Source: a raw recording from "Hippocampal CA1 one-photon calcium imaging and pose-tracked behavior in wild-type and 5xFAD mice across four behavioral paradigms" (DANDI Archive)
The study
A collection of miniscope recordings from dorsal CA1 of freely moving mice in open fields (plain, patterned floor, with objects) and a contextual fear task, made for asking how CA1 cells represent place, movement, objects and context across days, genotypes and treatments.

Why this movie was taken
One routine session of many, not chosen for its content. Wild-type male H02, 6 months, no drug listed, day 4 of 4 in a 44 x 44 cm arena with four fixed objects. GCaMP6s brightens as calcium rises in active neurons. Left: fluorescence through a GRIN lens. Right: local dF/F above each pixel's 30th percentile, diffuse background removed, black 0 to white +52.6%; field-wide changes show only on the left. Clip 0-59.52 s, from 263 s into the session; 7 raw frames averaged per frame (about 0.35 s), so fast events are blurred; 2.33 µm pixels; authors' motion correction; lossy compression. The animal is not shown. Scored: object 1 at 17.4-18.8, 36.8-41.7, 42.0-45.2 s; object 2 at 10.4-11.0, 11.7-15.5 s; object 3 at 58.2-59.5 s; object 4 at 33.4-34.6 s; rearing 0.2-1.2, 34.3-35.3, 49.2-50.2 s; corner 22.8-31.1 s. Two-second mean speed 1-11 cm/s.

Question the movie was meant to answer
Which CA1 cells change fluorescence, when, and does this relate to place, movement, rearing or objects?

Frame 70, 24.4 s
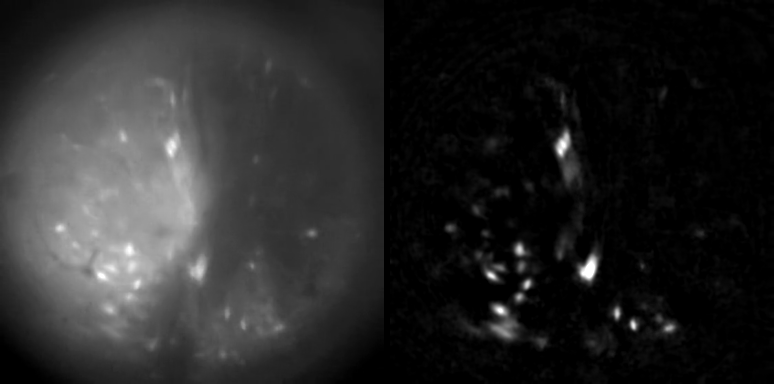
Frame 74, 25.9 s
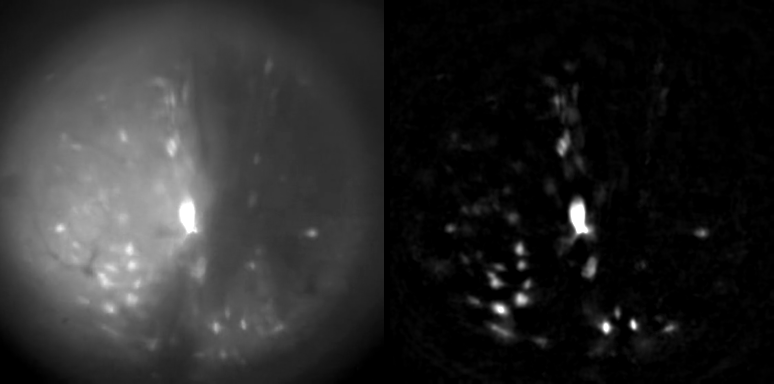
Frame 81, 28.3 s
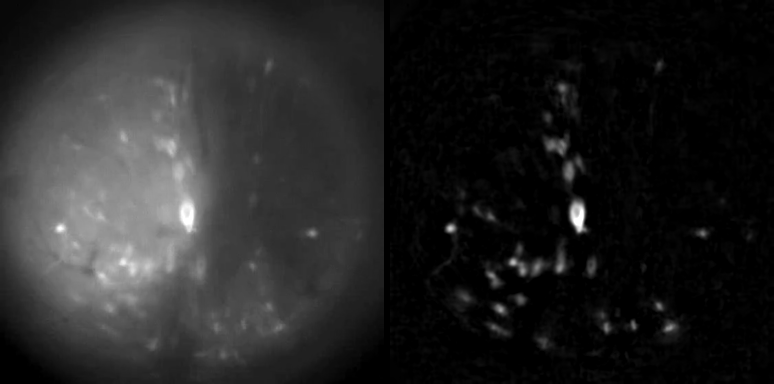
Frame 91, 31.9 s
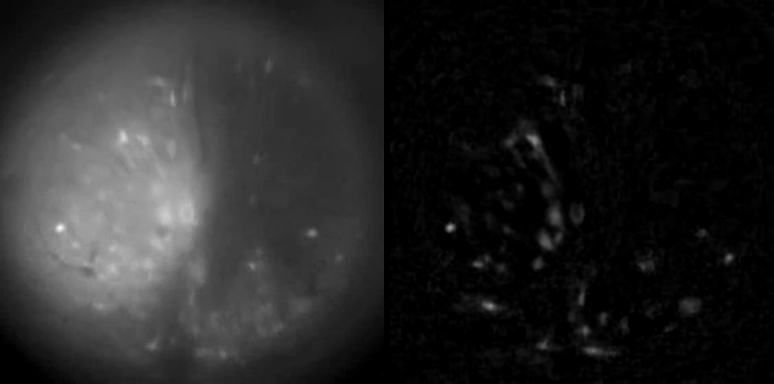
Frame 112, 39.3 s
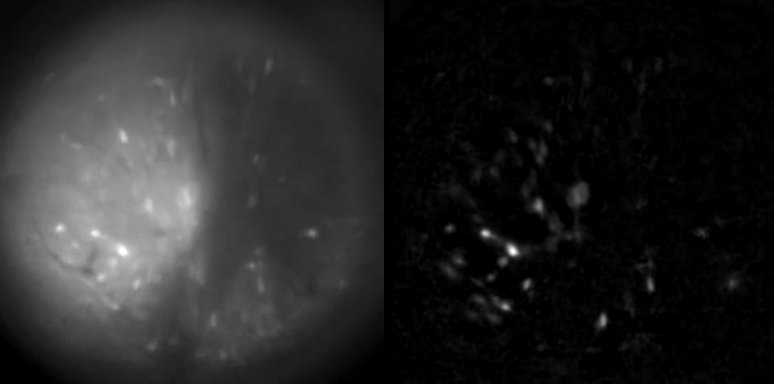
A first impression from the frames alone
Two constantly bright cells on opposite sides enter unusually long elevated states in overlapping time, each with a line-like extension. Seen: the lateral cell in the dimmer half stands out from about 25.5 s and the far-left cell from about 26.6 s. Both remain visible in dF/F through 34-35 s and faintly to about 39 s, after the surge around them has collapsed. Both are also bright in raw fluorescence throughout. A winding line leaves the left cell at 28.3-28.7 s and a short horizontal line crosses the right one at 26.9 s. Inference: ten seconds is long compared with neighbouring transients. Tonic firing in interneurons, high-expressing cells that buffer calcium, or slow glial calcium would fit, since the CAG promoter is not neuron-specific. The surge could have triggered both. A small focus change acting on two bright objects is the main dull alternative.

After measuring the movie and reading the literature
Two distant hippocampal cells stay bright together once
In a freely moving mouse, two always-bright hippocampal cells about 0.6 mm apart, each with visible processes, were raised together for about 12 seconds in one of two one-minute clips; they look like inhibitory neurons, and one of them follows running speed, but the pairing itself could be coincidence.

First, what did not hold. If the pair is treated as one chosen from all possible pairs, its correlation is not exceptional: with every trace shifted independently the best pair usually does better (selection-corrected p=0.99). On day 1 the same two cells correlate at 0.47-0.50 (p=0.13), as well as 106 of 2,016 far pairs or fewer, and have no long joint elevation. Both cells rose clearly after one of three population surges on day 4 and, less, one of four on day 1. The full session and cell labels, which would settle this, were not available.

What is seen: two cells about 590 µm apart are bright at rest and rise together in one of two clips. The left nearly triples its local signal, peaking at 27.6 s; the right doubles, peaking at 26.9 s. Both are high from 23.7 to 36.1 s. They correlate at 0.75 without lag, and at 0.62 outside 21-41 s. Only the left is unusually slow, with a half-width of 9.6 s against a median of 2.8 s; the right has an ordinary 3.5 s peak and then a raised baseline.

The lines are processes. A bent, branching one 100-120 µm long leaves the left cell; the right is bipolar. Each follows its own soma best. Stable spots elsewhere do not rise, and the right cell's width is constant, so focus is unlikely, though image sharpness does correlate with the right cell at 0.49. Averaging 0.35 s per frame cannot make a ten-second event; the one-minute excerpt limits all statistics.

The firmest functional result concerns the right cell. Its signal follows smoothed speed on both days, correcting for the time constant chosen (r 0.70 and 0.71; permutation p 0.008 and 0.02). A third bright cell does the same (0.84, 0.82). The left does not reach significance on either day (p 0.055, 0.24). Speed was moderate at 22-28 s and leaves a pair correlation of 0.60 when removed, so it does not explain the peak.

In-plane processes, high resting fluorescence and graded signals suggest interneurons, about 0.6 likely; this is inference. Whether the joint episode reflects shared drive (0.5) or coincidence (0.35) is open. Astrocytes are less likely and highly expressing pyramidal cells remain possible.

The nearest work opened is PMC6428725: horizontal CA1 oriens interneurons whose soma and in-plane dendrites rise together in locomotion, six of nine following speed. PMC11501041 shows that interneurons correlate more than pyramidal cells. The record does not describe these cells and no paper was found. What is left as new is an example in a freely moving mouse, in two unlabelled cells.

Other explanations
(1) Coincidence of two slow traces, 0.35. For: selection-corrected p=0.99, no significant repeat on day 1, only one joint long bout. Against: r=0.62 outside the event; 1 of 159 at this separation on day 4; frame-to-frame changes correlate 0.37 (but rank 36 of 1,664).
(2) High-expressing (calcium-buffered) pyramidal cells, 0.25 as identity of one or both. For: L's slow decay and high baseline, no reliable speed link in L. Against: R's bipolar in-plane processes and speed link on both days.
(3) Astrocytes or other glia, 0.08. For: CAG promoter, slow, movement-linked. Against: compact soma with a long thin process in L, bipolar shape and a fast 3.5 s peak in R. No label.
(4) Surge triggered both, 0.2 as a contribution. For: the 25.2 s surge is followed by rises of 24.8 (L) and 15.6 (R). Against: no such joint rise after the 18.8 and 50.0 s surges (0.6/0.5 and -5.7/2.1); day 1 one modest joint rise (6.9/11.3) in four.
(5) Focus or brightness, 0.04. Against: stable spots do not rise and R's width is constant. For: sharpness correlates 0.49 with R.

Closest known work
Nearest: PMC6428725 (opened in passages): horizontally oriented oriens/alveus interneurons of CA1 imaged with dendrites in the focal plane; soma and dendrites rise together in locomotion, and 6 of 9 cells follow running speed. Same: in-plane processes active with the soma, speed link. Differs: head-fixed, two-photon, dendrites traced to identified cells.
PMC11501041 (opened in passages): labelled CA1 interneurons correlate with each other more than pyramidal cells do, at rest and in locomotion. Same direction as the pair; differs in labels and in a population test, which the pair here does not pass.
PMC10808551 (opened in passages): 63.7% of CA1 PV and 56.6% of SOM cells follow speed; interneurons often lack discrete transients.
PMC6861217 (opened in passages): OLM cells in slices show plateaus outlasting stimuli by seconds; possible mechanism, untested here.
Seen in search only: PMC6850773, PMC10278990.
Left as new: only the example in a freely moving mouse under a miniscope with a non-specific promoter, showing processes of unlabelled, probably inhibitory cells.

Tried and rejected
Focus: stable spots and Gaussian widths give no common change. Population drive: removing ROI mean or summed dF/F leaves r at 0.79 and 0.76. Speed as full cause: rejected (r=0.60 left). A special pairing: not supported after correction for choosing the pair. A regular surge trigger: not supported, 1 of 3 and at most 1 of 4 surges. Shared speed drive of both cells: holds for R only. Slow-and-bright cells as a speed-linked, mutually correlated class: far-pair median 0.24 and 0.29 in H02 on two days, but -0.34 in H33 and H23 (7 cells each), 0.13 and 0.21 in the near-immobile movies (6 cells each). Circular-shift p values were set aside as too lenient.
Could processing have made it? The 7-frame average (0.35 s) blurs fast events but cannot make a 10 s one. The 30th-percentile baseline and background removal affect only the right panel, and my traces are from the left. One-photon images project depth, so processes may belong to overlapping cells, and neuropil may add shared signal; the pair's r is stable at 0.70-0.75 over ring sizes and the cells are 590 µm apart. The one-minute excerpt is the main limit: it leaves few independent samples for such slow signals.

